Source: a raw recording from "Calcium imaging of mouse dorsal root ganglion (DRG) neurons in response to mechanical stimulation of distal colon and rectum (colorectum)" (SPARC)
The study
The authors image whole DRGs, ex vivo and still connected to the colorectum, while the gut is distended, sheared by fluid flow or exposed to chemicals, to find which neurons respond and where they lie.

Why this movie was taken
It is one of many recordings across ganglia, mice and stimuli, not chosen for what it shows, and may be uneventful. L2 ganglion, male mouse, 18.1 weeks, zymosan group (not explained in the record). The stimulus, read from the file name, is fluid flow along the colorectal lining (mucosal shear); onset times are not recorded. VGLUT2 sensory neurons express GCaMP6f (brighter when calcium rises); only a small share serve the colon. Widefield. Top: fluorescence, reduced in size. Bottom: same field, aligned, each spot's rise over baseline relative to its surroundings (black none, white 7%), lightly smoothed; it hides field-wide changes, and focus shifts, movement or debris can light it up. Rings or crescents there when tissue shifts are probably dust on the optics. 175 frames, one in 12 of 2100 kept, so brief events can be missed; 0 to about 35 s, timed from this mouse's other recordings. Scale unknown.

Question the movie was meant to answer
Do any neurons in this ganglion change their calcium signal during mucosal shear, and if so, where and when?

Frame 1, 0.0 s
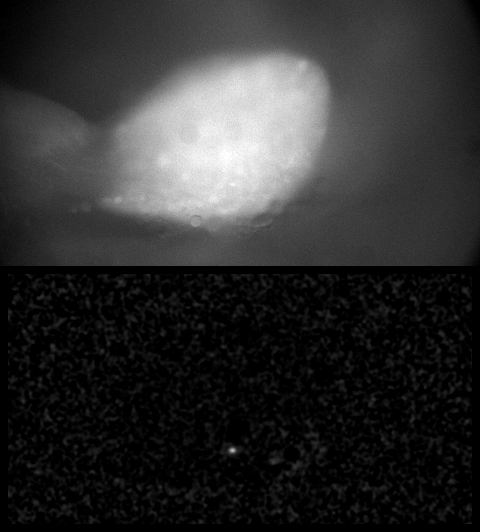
This is an L2 dorsal root ganglion, a packed cluster of sensory cell bodies whose axons run out to peripheral tissue and in to the spinal cord; the tissue tapering away at one end is probably its nerve or root. Shear on the colonic lining should open mechanically gated channels in mucosal endings, directly or through signals from the epithelium. Spikes then travel to the ganglion and invade the soma, where voltage-gated channels admit calcium and GCaMP6f brightens. Only a few neurons here serve the colon, so a real response should be sparse. Zymosan can inflame the gut and sensitise afferents in other work, but its effect cannot be judged from this recording alone.

Most of the ganglion is quiet relative to its baseline: the VGLUT2 neurons glow together, with resting GCaMP6f and out-of-focus light blurring individual somata. The exception is one compact spot toward the lower margin, already raised and coinciding with a small bright point in the fluorescence image. It may be a neuron with elevated calcium, either spontaneously active or already driven, or a bright particle or slight focus difference. A faint patch nearer the lower flank is less convincing. Without an onset time, whether the spot decays or recurs will be the useful test.

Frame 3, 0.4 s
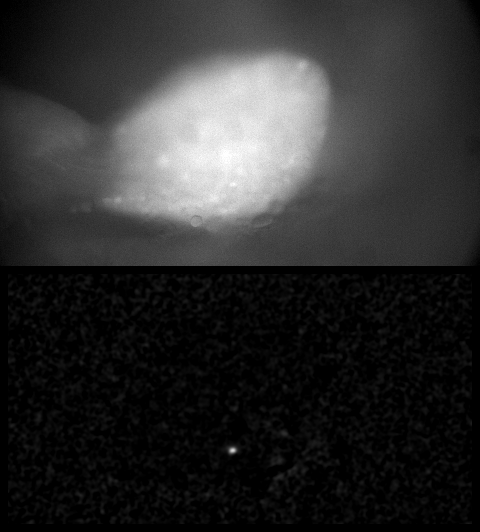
The one neuron signalling near the lower margin is still gaining calcium: its spot holds its place and brightens by about a fifth over these 0.4 s, and no other soma joins it. A rise that builds in place argues against random noise and against a static bright particle, though a focus drift is still possible. If it is a neuron, spikes are still arriving and calcium enters faster than pumps remove it. In other work with this indicator, DRG somata usually return to baseline within 1 to 2 s, and spikes above about 0.5 Hz begin to add up (PMC6513768), so a short train would be enough to produce this climb.

The faint patches along the lower flank remain weak and irregular and lie beside a dark, curved band, which fits slight tissue movement or focus change there better than calcium entry into individual neurons. Nothing here can be tied to shear.

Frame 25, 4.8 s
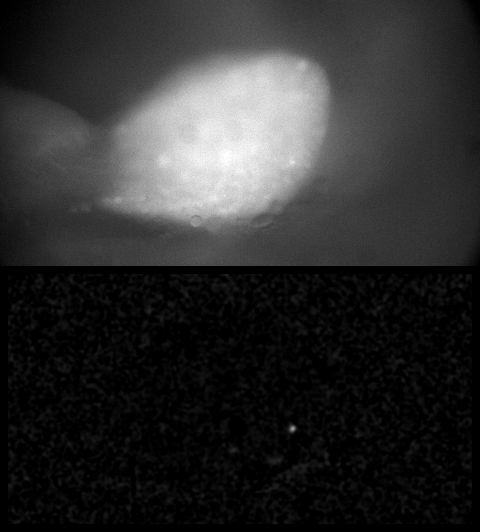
Two sensory neurons now appear to be signalling in turn. The first, near the lower margin, peaks at about 1.2 s, then dims over the next three seconds until little remains, and its bright point also fades from the fluorescence image. That rise and decay in place make the static particle or focus offset raised earlier unlikely. It fits a soma whose firing has slowed or stopped, with pumps in the plasma membrane and ER, and probably mitochondria, clearing its calcium. A faint, diffuse patch beside it from about 2 to 3 s is too weak to call a neuron.

A second compact soma, near the flank away from the tapering end, lights from about 3.8 s, peaks at 4.4 s and has already lost about a fifth of its peak by 4.8 s, as expected of a burst lasting only a fraction of a second. Both spots are visible at 4.0 s, so this is not one particle drifting across. The neurons' staggered timing could reflect independent spontaneous firing, or shear reaching separate endings at different moments; without an onset time, neither can be assigned to the stimulus. The rest of the ganglion shows no comparable local response.

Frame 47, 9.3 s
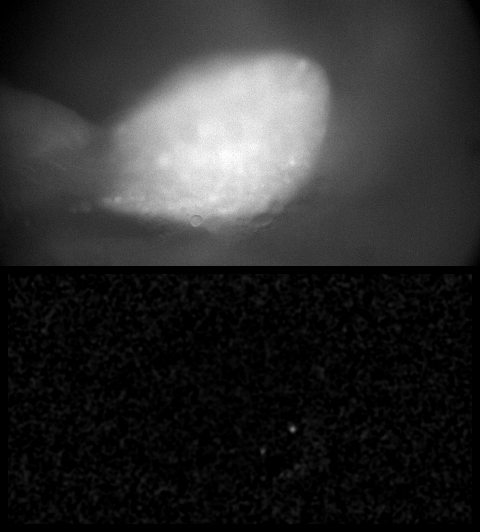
The flank neuron fires in repeated bouts rather than staying active: its calcium halves within about 1 s of its peak and is nearly gone by 6.2 s, flickers up weakly at 6.6 to 6.8 s, returns to background by about 7.6 s, then climbs again at the same spot to 9.3 s, when its bright point is clear again in the fluorescence image. The first neuron took nearly 2 s to halve, so the faster clearance here suggests a smaller calcium load, a smaller soma or stronger pumping. The return to baseline and recovery in place argue against debris.

A third, weaker soma becomes active near the lower margin, between the first neuron and the flank neuron. It rises from about 8.2 s, peaks at 8.9 s and has partly dimmed by 9.3 s. Its site is clearly separate from the first neuron's, which stays dark, so this is a different cell. The near-simultaneous rises could mean a shared drive such as shear, but one coincidence may be chance. The new soma dims while the flank neuron keeps climbing, so a focus shift brightening both is unlikely. The diffuse flank haze persists while the flank neuron is dark, so that movement alone does not explain its bouts.

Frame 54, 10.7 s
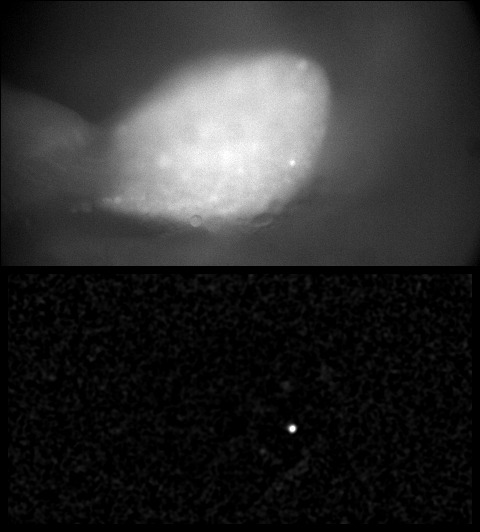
The flank neuron moves from modest activity into a much stronger burst. Its calcium creeps up from 9.3 to 9.7 s, then jumps by 10.1 s and stays at the top of the 7% scale through 10.7 s. In the fluorescence image its soma stands out clearly and levels off by about 10.3 s, near 17% above its surroundings. A step this fast probably means spikes arriving at a higher rate, with calcium entering through voltage-gated channels faster than pumps remove it, until the two balance.

The weaker soma near the lower margin does not simply hold: it brightens a second time from 9.3 s, peaks at 9.9 s and fades to a trace by 10.7 s. Its second rise overlaps the flank neuron's jump, which could reflect a shared drive, but it then falls while the flank neuron stays high. That divergence argues against a simple focus shift brightening both; endings that differ in threshold or adaptation, or independent bursts, would fit.

A faint, broader patch deeper in the ganglion, on the side of the flank neuron away from the lower margin, appears by 10.1 s and persists; it may be a neuron below focus, but slight tissue movement is also possible.

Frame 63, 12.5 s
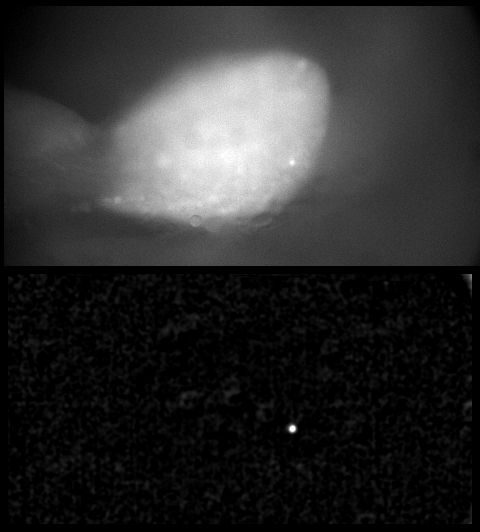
The flank neuron holds its calcium high for the whole interval, keeping its bright soma at the top of the 7% scale through 12.5 s. The fluorescence image, which is not clipped at 7%, shows the soma level at about 17% above its surroundings, so no larger peak is decaying out of sight. It has been there for about 2.4 s, longer than the time needed to clear most of its earlier, weaker bout, so spikes are probably still arriving and calcium entry is keeping pace with the pumps.

No other neuron convincingly joins it. The weak soma near the lower margin is lost in the background by about 11.9 s, and the broader, deeper patch also fades, so it remains an unconfirmed neuron. The faint crescents inside the ganglion at 12.5 s appear as the tissue shifts, so they are probably dust rather than new activity; the flank soma holds steady through that shift. Sustained firing in one cell could be a slowly adapting afferent or ongoing spontaneous discharge. In other work, mouse colonic mucosal afferents are generally silent at rest and answer light stroking with a brief burst (PMC6288476), so a long discharge is not what that class would be expected to give.

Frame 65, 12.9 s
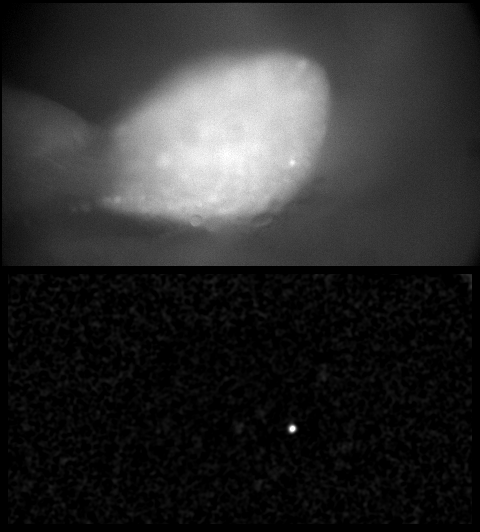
The flank neuron is still holding its calcium high, with no visible decline through 12.9 s, and remains the only convincingly active cell in the ganglion. Its soma has now been at the top of the 7% scale for about 2.8 s, and the unclipped fluorescence image shows no underlying decay, so continued spiking is much more likely than a single brief burst.

The faint crescents deeper in the ganglion have gone by 12.7 s as the tissue moves back, while the flank soma is unaffected, which supports reading them as dust rather than neuronal calcium. The two neurons near the lower margin stay silent, and the faint smudges left elsewhere are no stronger than background flicker. One persistently active cell among many quiet neighbours fits the sparse colonic supply to this ganglion, but without an onset time it does not show that shear is driving it.

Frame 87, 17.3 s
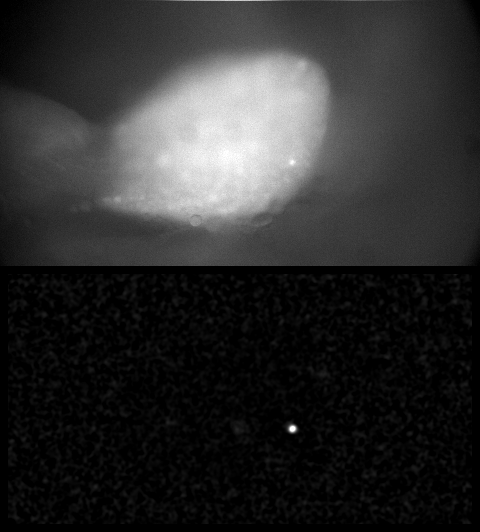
The flank neuron is firing persistently rather than coasting on one large burst: its soma stays at the top of the 7% scale at every sampled moment through 17.3 s, about 7 s after its jump. In the fluorescence image it keeps roughly the same brightness throughout, apart from a slight sag around 14 s that recovers, and this cell earlier cleared most of a weaker rise in under 2 s. Together these rule out a decaying peak as the explanation. Repeated spikes are probably keeping calcium entry balanced against extrusion and ER uptake, though impaired clearance in an unhealthy cell could look similar.

The neurons near the lower margin remain silent. A very faint, broad patch deeper in the ganglion, above the first neuron and at a different site from the one seen near 10 s, is present around 13 to 14.5 s, is lost by 15.5 s and hints at returning at 17.3 s; it is barely above background, so it remains an unconfirmed, perhaps out-of-focus, cell. The lasting plateau fits tonic spontaneous discharge, or a slowly adapting afferent of some kind; it is longer than the brief bursts that mouse mucosal afferents give to light stroking in other work (PMC6288476).

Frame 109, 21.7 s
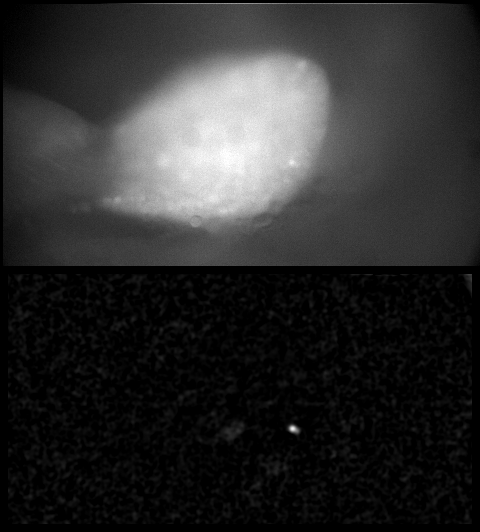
The flank neuron's long plateau is breaking, and two further neurons have probably been active beside and above it. The original soma stays clipped to about 20.3 s, then dims, and by 21.7 s it is below the 7% limit, as expected if firing slows and pumps overtake calcium entry. From about 18.1 s a lobe grows on its side facing the ganglion margin, pauses near 19.1 s, then jumps to a peak at 19.9 s, with a second point in the fluorescence image. The original core stays in place and no brighter while the lobe rises, so this is an adjacent soma rather than motion smear or scattered light. The lobe has halved by 21.5 s, sooner than its neighbour. Their overlapping decline could reflect waning shear or separate adaptation.

A compact spot deeper in the ganglion, on the side away from the lower margin, rises within about 0.6 s to a peak at 19.3 s and fades over the next 1.5 s. It lies at the site of the faint patch seen near 10 s, and its fast rise and slower fall are those of a calcium transient, so it is probably another neuron firing a short burst.

The broad patch above the first neuron persists, and from about 21.3 s its end nearer the tapering nerve or root begins to brighten weakly; the tissue is shifting by 21.7 s, so this is not yet secure.

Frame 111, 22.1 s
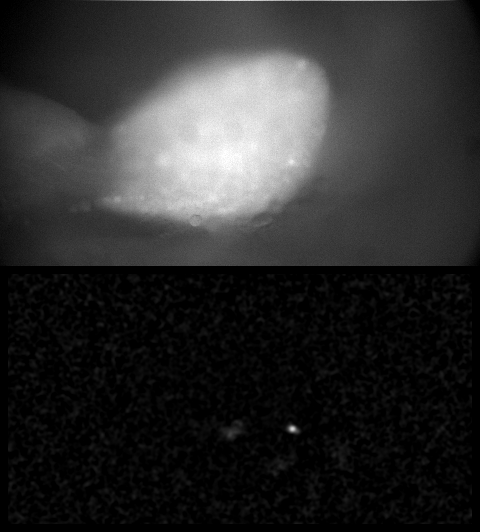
The flank neuron is still winding down, but slowly. Its core dims a little further from 21.7 to 22.1 s, and the adjoining lobe, probably its neighbour, fades with it. About 1.8 s after the plateau began to break, the main soma still keeps more than half its plateau signal, whereas its earlier, weaker bout was nearly gone that long after its peak. Spikes are therefore probably still arriving at a reduced rate, although a heavy calcium load after 10 s of activity, with mitochondria slowly releasing what they took up, could also prolong the decay. The dimming continues as the tissue drifts back toward its earlier position, so defocus is a less likely cause.

The broad, deeper patch grows slightly brighter over the same interval. That could be calcium rising in an out-of-focus neuron, but it is uneven, with a faint rounded edge, so dust or tissue movement remains possible. New haze beyond the flank lies outside the ganglion and is not neuronal activity.

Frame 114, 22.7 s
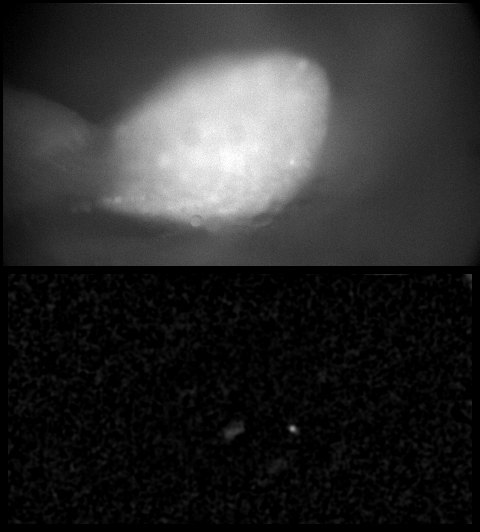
The flank neuron keeps clearing calcium faster than it enters. Its soma dims steadily from 22.1 to 22.7 s without moving, and the adjoining lobe, probably its neighbour, shrinks to a faint fringe. The main soma is still clearly above baseline about 2.4 s after its plateau began to break. No new burst interrupts the fall, which fits firing that is tapering off or has stopped, with the calcium stored during the long plateau draining slowly through pumps and mitochondrial release. The field is shifting slightly again, so a little defocus may add to the dimming.

The deeper patch does not fall with it. It stays about as bright while its ragged outline gathers into a broader oval, perhaps an out-of-focus neuron with calcium still raised, but a shape that changes as the tissue moves could equally be dust or displacement. The haze beyond the flank fades over the same interval, as expected of a movement effect. No other soma becomes active.

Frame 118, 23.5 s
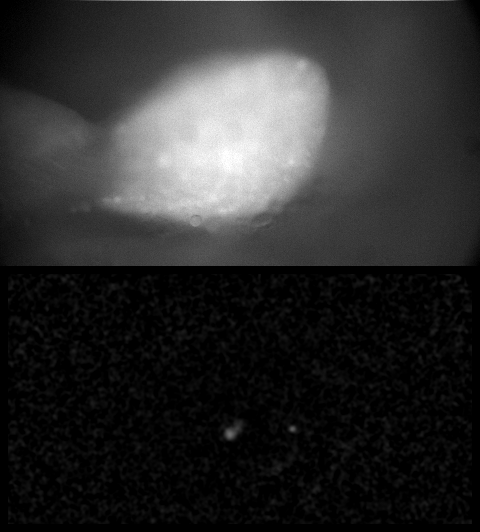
A deeper neuron is probably becoming active as the flank neuron winds down. Within the broad patch, a compact, rounded spot at the end nearer the tapering nerve or root brightens from 23.1 s and exceeds the flank soma by 23.5 s, while the rest of the patch stays dim. The same end has been weakly raised since about 21.3 s, so this looks like a low-rate start followed by faster firing, with spikes now admitting calcium into one soma faster than it is cleared. The dimmer part may be a second cell or scattered light. The spot is wider than the flank soma, as expected of a larger or slightly out-of-focus neuron. It builds over several frames while the tissue jitters back and forth, which weakens the dust or displacement reading, though a change in focus remains possible.

The flank neuron keeps dimming and its adjoining lobe is nearly gone, so calcium removal still outpaces entry there. These opposite trends argue against a single shared drive, but do not exclude shear recruiting endings at different times.

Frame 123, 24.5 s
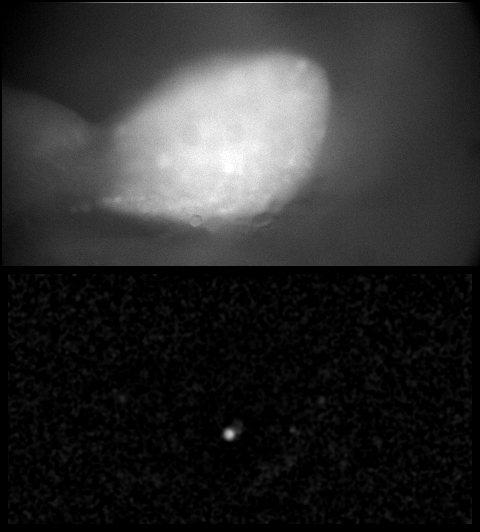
The deeper neuron is now clearly active, and the flank neuron has almost finished clearing its calcium. The deeper soma climbs quickly from 23.5 to about 24.1 s and more gently to 24.5 s, without reaching the 7% limit. That slowing suggests pumps are catching up with the calcium its spikes admit. It stays round and fixed while the tissue shifts back and forth, so dust or displacement is now an unlikely explanation. The dim part of the patch beside it fades as the soma brightens. Light scattered from this soma should have risen with it, so the dim part is more likely a separate out-of-focus cell or a residual focus effect.

The flank soma is barely above background by 24.5 s, about 4 s after its plateau broke, with no new burst. This handover fits endings reached by shear at different times, or independent spontaneous firing. The faint smudges along the flank and nearer the tapering end are too weak to call neurons.

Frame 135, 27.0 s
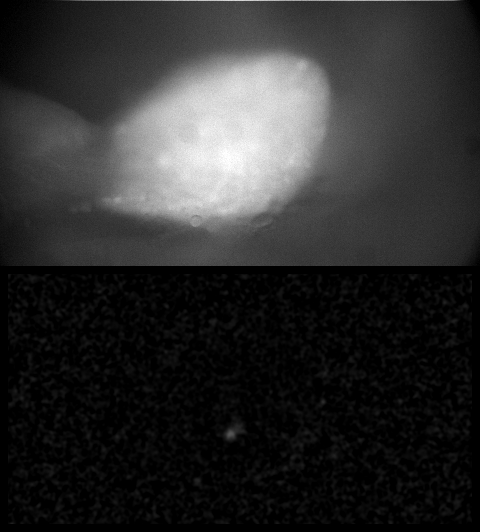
The deeper neuron has slowed or stopped firing and is clearing its calcium. Its soma holds near its peak until about 24.9 s, then dims steadily to about 40% of that level by 27.0 s. After its weak start it took about 1.5 s to climb to its peak, and it now takes about 2 s to halve, which fits a burst of spikes lasting a second or two, followed by extrusion and ER uptake with little renewed entry. Unlike the flank neuron, it never shows a long plateau, so its drive was probably briefer or it adapted faster.

The dim part of the patch beside it does not fall with the soma and is, if anything, slightly clearer by 27.0 s, which supports a separate source, perhaps an out-of-focus cell. Its earlier fading may partly reflect the bright soma raising the local reference, so it need not mean that calcium fell there.

The flank neuron is now lost in the background, and no other soma convincingly takes over; a faint point farther up the flank, at a different site, is too weak to call. A general decline would suit shear ending, but equally the chance end of independent bursts.

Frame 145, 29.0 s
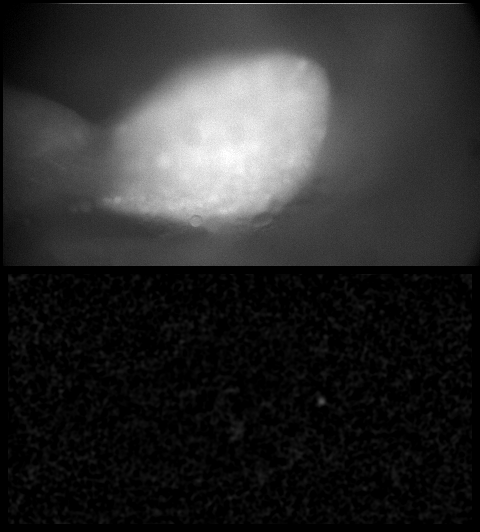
A different neuron, farther up the flank, has probably begun to fire just as the deeper neuron finishes clearing its calcium. A compact spot there is barely above background from 27.4 to 28.4 s, visible at 28.6 s and clearly brighter at 29.0 s. It lies well away from the soma that held the long plateau, whose own site stays dark, so the plateau neuron has not resumed. A few spikes would be enough for so modest a rise. The tissue shifts as the spot appears, so focus could contribute; whether it keeps rising will tell.

The deeper soma's rounded core fades into the neighbouring patch by about 28.0 s, fitting continued extrusion and ER uptake without new firing. The patch outlasts it, then weakens slightly by 29.0 s, so a separate dim cell remains possible.

A tiny point at the lower margin from 27.0 to 27.6 s is too weak to call renewed firing there. A new cell starting now weakens the idea of a general decline as shear ended, but independent spontaneous bursting fits equally well.

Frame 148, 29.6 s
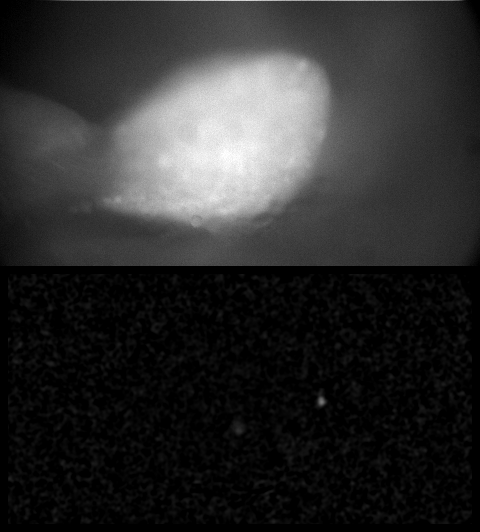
The upper flank neuron keeps gaining calcium: its spot climbs at the same site to well above its 29.0 s level by 29.6 s, though still below the 7% limit, while the plateau neuron's site stays at background. The rise continues after the tissue shift seen at 29.0 s, so focus alone is now an unlikely cause. A build-up over about 1 s probably reflects a short run of spikes adding calcium faster than the pumps remove it. A faint extension beside the spot by 29.4 to 29.6 s is too weak to show that a second cell has joined in.

The ragged deeper patch gathers into a dim, rounded spot and brightens slightly, but this lies beside the deeper neuron's site rather than on it, so that neuron has not resumed. It could be an out-of-focus neighbour, although a focus change could also sharpen it. If both rises are real, they could share a drive such as shear, but independent events coinciding by chance fit equally well.

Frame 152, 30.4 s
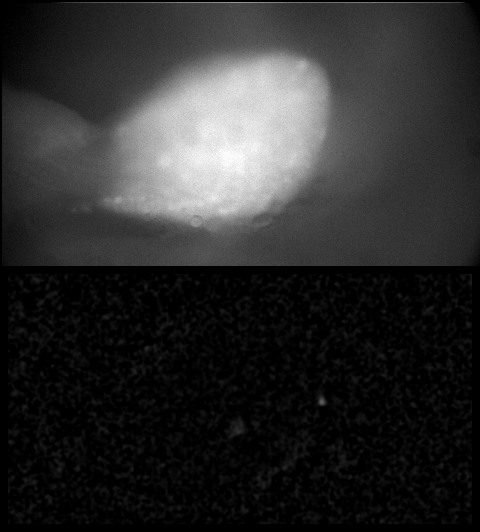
The upper flank neuron's bout peaks at about 29.8 s and is already ending, without building into a plateau. Its soma dims by nearly a third between 30.0 and 30.4 s, still in place and well above baseline. After the climb to its peak, this fits a short run of spikes whose calcium entry is now outpaced by extrusion and ER uptake. The tissue shifts again at 30.4 s, so some of the last dimming could be defocus. The plateau neuron lower on the flank, and its neighbour, stay dark.

The deeper patch does not develop into firing: it loses its rounded core by 30.0 s and spreads into a dim, uneven patch by 30.4 s. That weakens the suggestion that a second cell was rising together with the upper flank neuron, and favours residual out-of-focus signal or displacement. The faint haze that strengthens along the lower flank is diffuse and comes with the shift, so it is more likely movement than neurons recruited by shear.

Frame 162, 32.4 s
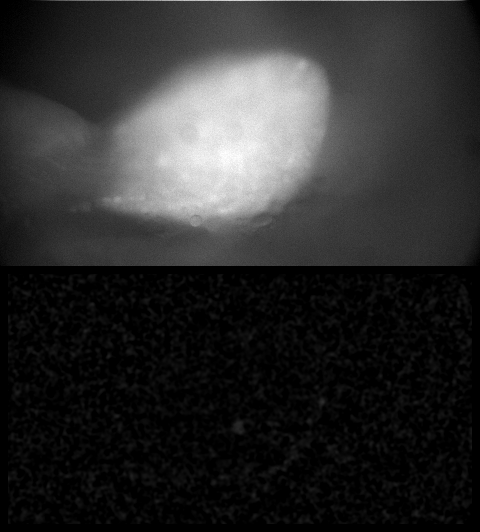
The upper flank neuron is ending its short bout: its calcium falls gradually from 30.4 s and only a trace above background remains by 31.8 to 32.4 s. The decline continues at one site while the tissue moves back and forth, so it is mostly calcium removal rather than the defocus considered at 30.4 s. It halves about 1.4 s after its peak, close to the 1 to 2 s in which DRG somata usually recover with this indicator in other work (PMC6513768), so little further firing is needed to explain the tail. The drive to this cell was evidently far briefer than that behind the plateau neuron.

The deeper patch stays dim but gathers again into a rounded spot by 31.8 to 32.4 s, without clear brightening. It lies beside the deeper neuron's site, which is at background, and has kept much the same level since well before that neuron fired. It is therefore not that neuron's residual calcium; a slow change of focus or a dim neighbour is likelier. No new soma joins in. This quiet could follow the end of shear or be a gap between spontaneous bouts.

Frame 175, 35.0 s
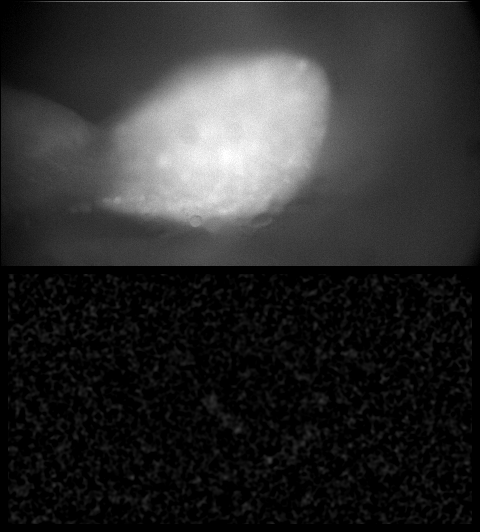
The ganglion ends the recording close to rest. The upper flank neuron's calcium falls to a faint trace by about 33.2 s, barely distinguishable from background flicker, with no convincing new bout by 35.0 s. Its firing has stopped or become too sparse to detect.

The dim patch beside the deeper neuron's site holds to 33.2 s and weakens by 33.8 s. From 34.2 s a faint oblique streak replaces it, reaching toward the tapering end. A second dim cell could contribute, but the change of outline as the tissue shifts favours displacement or focus. Background grain is also stronger at 35.0 s, so small specks there are not responses.

Overall, two neurons near the lower margin were active early, one fading from the start and one with two brief peaks near 9 and 10 s; the flank neuron fired a short bout and then a 10 s plateau, with a probable neighbour joining late; a cell farther in probably fired briefly near 19 s; and the deeper neuron and an upper flank neuron each gave one clear transient. Such sparse activity is compatible with colonic afferents, but staggered timing without a known onset leaves shear and spontaneous firing indistinguishable.

